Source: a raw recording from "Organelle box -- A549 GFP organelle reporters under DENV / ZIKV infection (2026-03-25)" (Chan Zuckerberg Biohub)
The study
Live human A549 lung adenocarcinoma cells, each well carrying one GFP-tagged organelle marker, were imaged in 3D every 6 h on a spinning-disk confocal in two uninfected wells, a dengue-infected well and a Zika-infected well.

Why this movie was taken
It is one of 9 dengue fields (well C4) with this marker; the collection also has 9 Zika fields (D4) and 17 uninfected fields (A4, B4) for comparison. It was not chosen for what it shows and may be uneventful. Left: GFP-tagged SLC3A2, a plasma membrane marker, as a maximum projection that may not span the cells' whole depth, reduced in size, with fixed contrast and gamma 0.7; the brightest parts can saturate. Right: label-free phase, one plane, reconstructed from brightfield. Scale 0.353 µm per pixel. Four frames, at 0, 6, 12 and 18 h after the first; filming began a few hours after virus was added, exact delay and dose not given. No channel reports which cells are infected. Cells can move, divide or detach unseen between frames; bleaching, drift and focus are uncorrected. Fields of one well may overlap and are not independent replicates.

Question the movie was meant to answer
Do the distribution or brightness of the SLC3A2 signal, or the cells' shape, number and appearance in phase, change over 18 h in the dengue-infected well, and does any change differ from uninfected wells?

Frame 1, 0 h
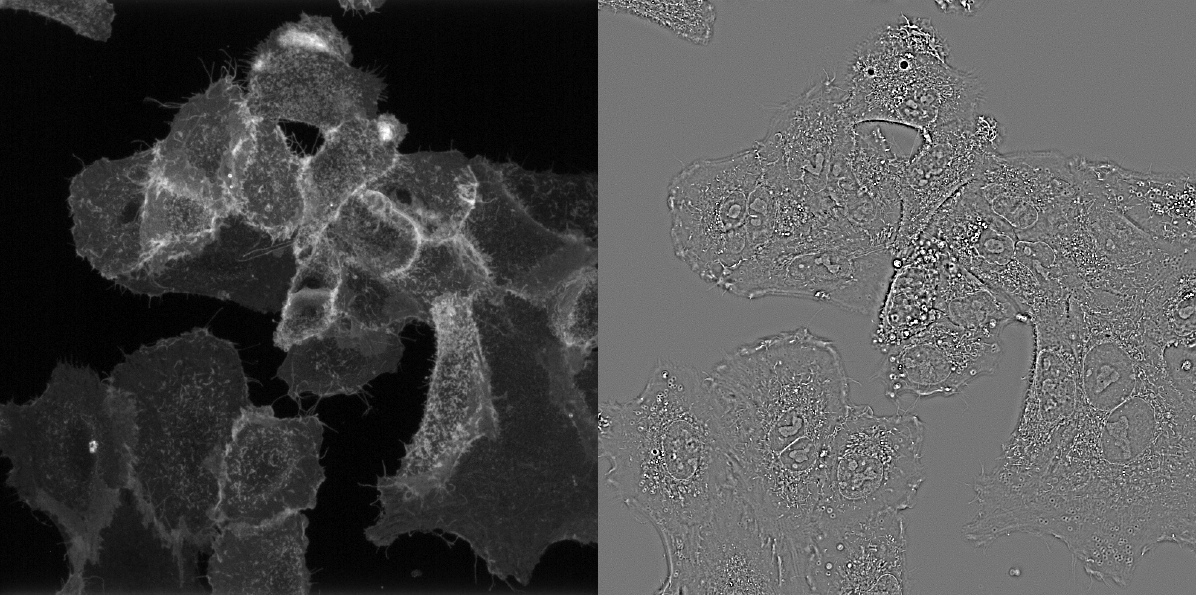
These A549 lung adenocarcinoma cells carry GFP on SLC3A2 (CD98 heavy chain), a glycoprotein that is made in the ER and delivered to the plasma membrane. There it partners with light chains such as LAT1 to exchange amino acids, and it also supports β1-integrin signalling. Dengue virus is known to enter by endocytosis and rebuild ER membranes for replication, so infection could in principle alter SLC3A2 synthesis, delivery or retrieval, or the cells' adhesion. No channel shows which cells are infected.

At this first time point, the cells form well-spread, loosely joined islands with open substrate between them. SLC3A2 is mostly at the surface: it outlines filopodia and fine fibres at free edges, and short streaks and dots over the cell tops are probably microvilli and small folds. Cell contacts look bright, at least partly because the projection stacks upright and overlapping membranes there. Neighbours differ about threefold in signal, which probably reflects differing expression as well as cell height.

Most cells have intact nuclei with clear nucleoli in phase. Two large, flat, SLC3A2-dim cells, one in the lower island and one at right, each already show two nuclei side by side, so they are probably binucleate. Centrally, a compact cell or overlapping pair is crowded with granules and round bodies, some of which match a scalloped SLC3A2 margin and are probably blebs. Two cells at the upper island's margin bear compact, ruffled or blebbed protrusions, the brightest SLC3A2 in the field because membrane is piled up there. This could be ordinary stress or ruffling, so none of it marks infection.

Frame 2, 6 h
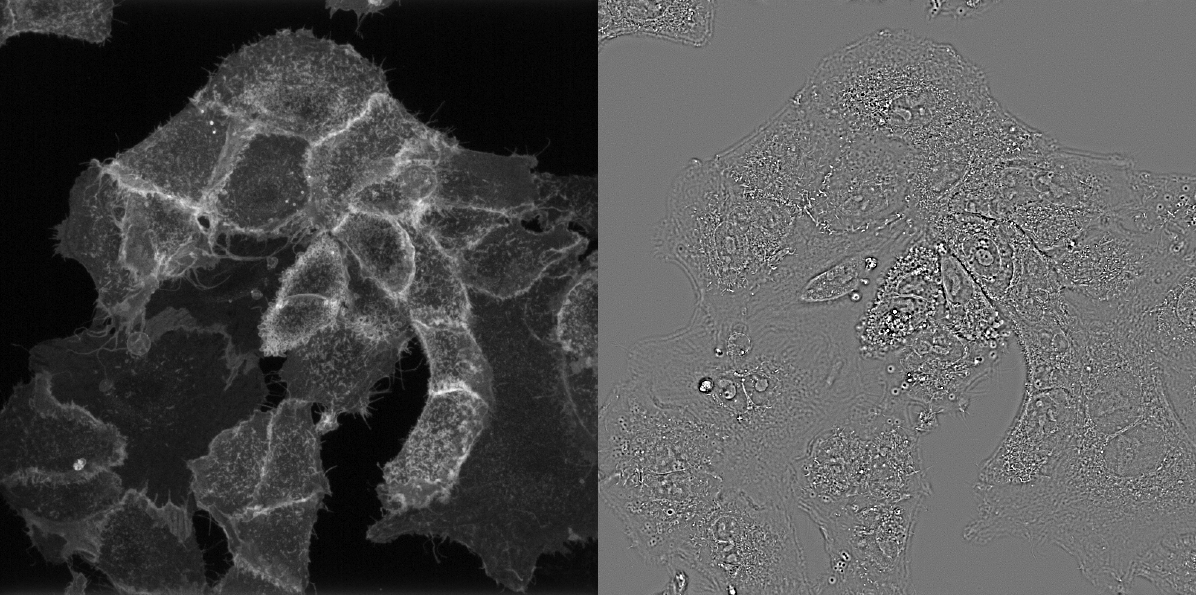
The cells have migrated and spread, closing most of the gap between the islands. The small opening inside the upper island has filled. Lower down, two large SLC3A2-dim cells have met: the flat cell under the upper island, and the two-nucleus cell of the lower island, whose nuclei have moved about 20 µm into the gap. A brighter ragged band between them is probably their overlapping lamellae. Fibres strung across these thin cells are probably retraction fibres or membrane tethers left as neighbours pulled apart. The ruffled protrusions on the upper margin are gone, replaced by a smooth, spread edge with short filopodia, which supports transient ruffling rather than lasting injury.

SLC3A2 still lies mainly at the surface, with straighter contacts and only a few bright puncta, possibly endosomes, so no clear internal retention appears. The elongated cell on the right is now a chain with straight borders between cells, consistent with division, though rearrangement could also do this.

The granule-rich central cells persist, now clearly two, with facing nuclei, and their outer edge is scalloped by SLC3A2-lined round bodies, so part of the granularity is probably surface blebbing. They could be recent daughters still spreading. A few round vesicles, the largest about 8 µm across, lie over the thin cells among the fibres and are probably shed or tethered membrane. None of this is specific to dengue.

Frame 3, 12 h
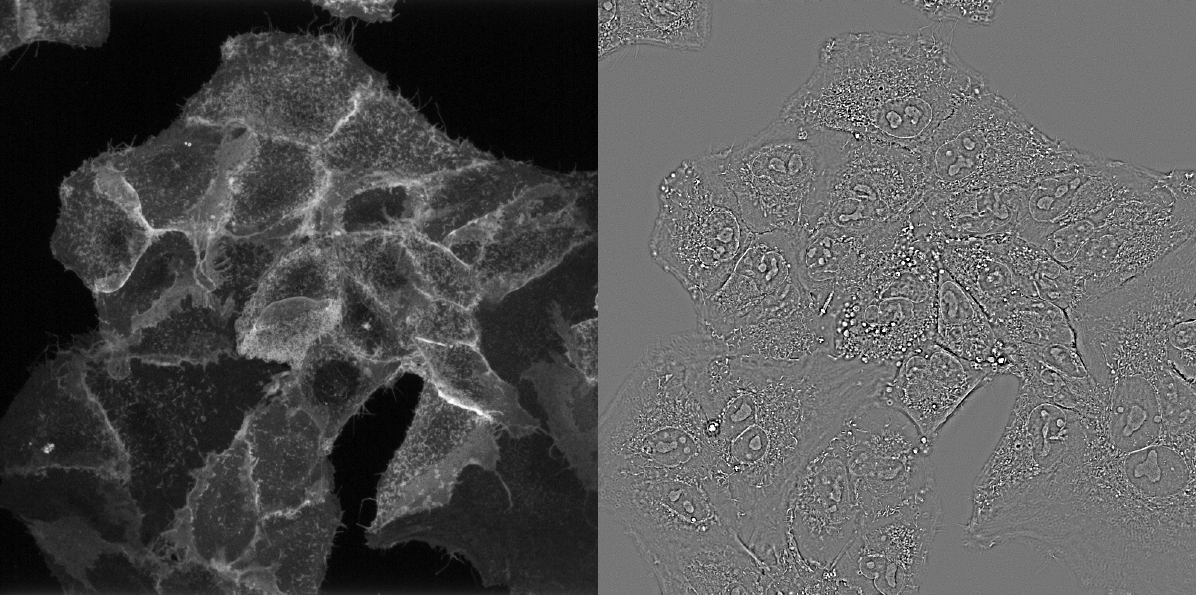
The cells keep crawling and flattening, and the separate islands have merged into a nearly continuous sheet. Cells with clear nuclei and nucleoli now lie where the fibres crossed, and most of the fibres are gone, probably retracted or resorbed as neighbours met. Ragged bands of stronger SLC3A2 signal where cells meet are probably overlapping lamellae, two or more membranes summed in projection. Below the granule-rich pair, one cell has spread into a bridge with a taut, concave free edge, suggesting actomyosin tension between its anchored ends.

SLC3A2 remains mainly at the surface. Some upper contacts are less sharp, but the island's typical and contact-level signals are each only about 6% below 6 h, a change that flattening, rearrangement or bleaching could explain as well as reduced delivery. Puncta over the bridging cell's nuclear region could be endosomes or surface projections.

The granule-rich pair survives and has spread, its outer edge still scalloped by blebs, and round bodies also cluster at the corner of the triangular cell beside it. Nuclei look intact, though their greater clarity may reflect focus. The bridging cell shows a two-lobed or double nuclear outline. The large dim cell at right keeps the two adjacent nuclei it had at 0 h, as does the dim cell in the lower island, so these are probably stable binucleate cells rather than new divisions. Nothing here specifically indicates dengue damage.

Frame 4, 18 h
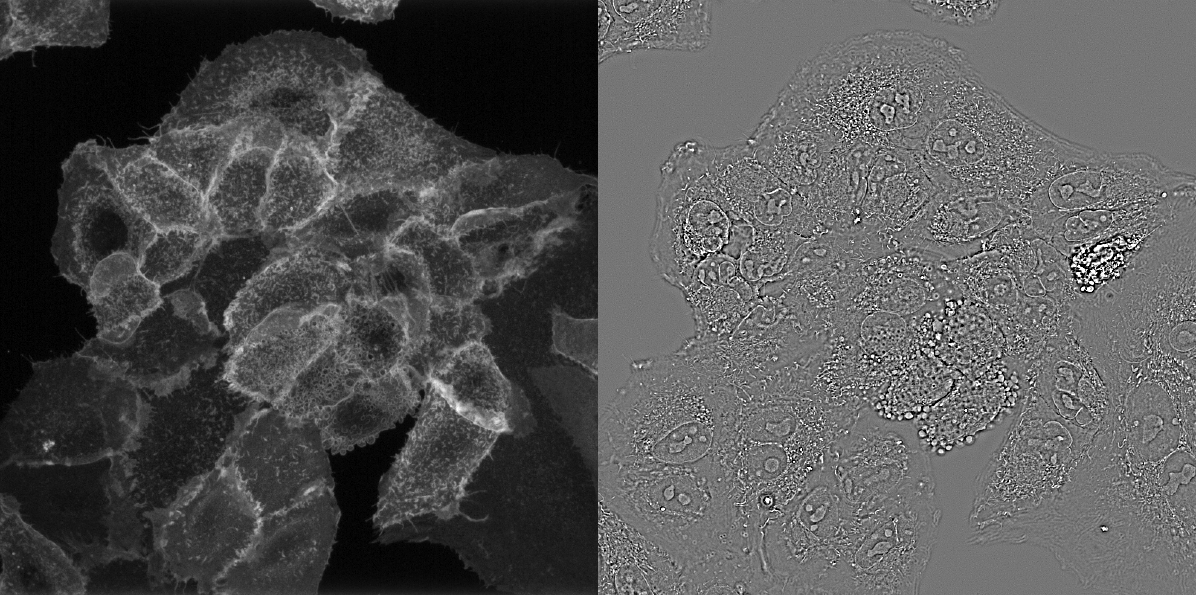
Three adjoining central cells are now blebbing intensely, while most of the sheet stays spread. SLC3A2 outlines packed rings about 1-2 µm across over these cells and a scalloped row of rounded bulges about 2-3 µm across at their free edge. Phase shows matching round bodies, so these are probably plasma membrane blebs where the cortex has detached or ruptured, although some rings could be vacuoles. Two of the blebbing cells lie where the single bridging cell was, and the edge there now bulges outward. That cell may therefore have divided unseen, leaving daughters that bleb as they respread; lost tension or injury is also possible. Blebs are known in cell rounding, cytokinesis and apoptosis alike (PMC10778383).

The same appearance is present in both uninfected wells. In one of their fields two adjoining cells bleb heavily at 6 h, less at 12 h, and have a smooth spread edge by 18 h, so blebbing here is neither specific to dengue nor a sign of death. Separately, a cell at right is overlain or replaced by a compact, coarsely granular mass with hazy SLC3A2 signal. It may be dying or may carry debris, and one frame cannot tell.

The adjacent granule-rich pair survives, flatter and with fewer granules. Upper-left cells have become more compact, with straight contacts again, and the island's typical signal is back to its 6 h level, so no sustained loss of SLC3A2 appears. The top cell has spread a broad lamella.

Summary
SLC3A2 is delivered to the plasma membrane, where it supports amino acid exchange and integrin signalling, so its GFP tag also traces the shape of the cell surface. At 0 h, A549 cells form loosely joined islands with filopodia at their free edges and stacked membranes at their contacts. By 6 h they have spread, closing the opening in the upper island, and two large dim cells have met across the gap below it. By 12 h the islands have largely merged, with overlapping lamellae where they meet and a taut bridge below the granule-rich pair. Division probably adds cells, though no mitosis was caught. Two flat dim cells keep paired nuclei from 0 to 18 h and are probably binucleate.

At 18 h, three adjoining cells beside that pair are covered in SLC3A2-outlined round bodies, probably blebs, two of them where a single bridging cell had been. A coarsely granular mass at right may be a dying cell or debris. Elsewhere the cells remain spread, with intact nuclei. The granule-rich pair, itself blebbed at its margin from 0 to 12 h, has flattened and lost many of its granules, and the ruffling seen on the upper margin at 0 h was gone by 6 h, so some unusual surface states are reversible.

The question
No dengue-specific change is seen in this field. SLC3A2 stays mainly at the surface in all four frames, with no clear internal retention or sustained loss. Its mean over cell area rises about 8% in 18 h, within the 1-18% rises of four uninfected fields from two wells. Shape and appearance do change: the cells spread and merge, covering 66% then 78% of the field, and uninfected fields fill in at least as much. The blebbing at 18 h also occurs in both uninfected wells, where it can resolve within 12 h. Cell number probably rises, but overlap and movement across the field edge prevent a firm count.

A second dengue field shows rounded bodies and clustered debris at 18 h that were not prominent in the four control fields. Two dengue fields without an infection marker cannot establish an effect of virus. In another study, A549 cells infected with dengue 2 showed no obvious change in morphology at 28 h (PMC3966871), so a quiet field would not mean the cells are uninfected.

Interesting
1. The round bodies at 18 h carry SLC3A2 and bulge outward at the free edge, so they are probably blebs; macropinosome-like vacuoles remain possible over the cell tops, and ER-derived vacuoles are less likely. Confidence is fairly high at the edge, moderate elsewhere. Z-stacks, fluid-phase dextran and an ER marker would separate these, while annexin V, a caspase reporter and a dead-cell dye would test for death.

2. The blebbing cells adjoin the granule-rich pair, and blebbing cells are often paired in uninfected wells too. Daughters respreading after mitosis would explain this more simply than spread of virus, but local injury or chance remain. Confidence in any link is low. Imaging every few minutes with lineage tracking, then NS3 or double-stranded RNA staining, and counting blebbing cells across all dengue and uninfected fields, would test it.

3. Large, flat, SLC3A2-dim cells persist beside bright, compact ones, as they do in uninfected wells. This could be stable expression differences or simply membrane area and height; that two of the dim cells are probably binucleate hints at large, possibly polyploid cells. Confidence in the pattern is fairly high, in the cause low. Surface antibody staining normalised to a membrane dye, with DNA content and amino acid uptake measured per cell, would distinguish them.

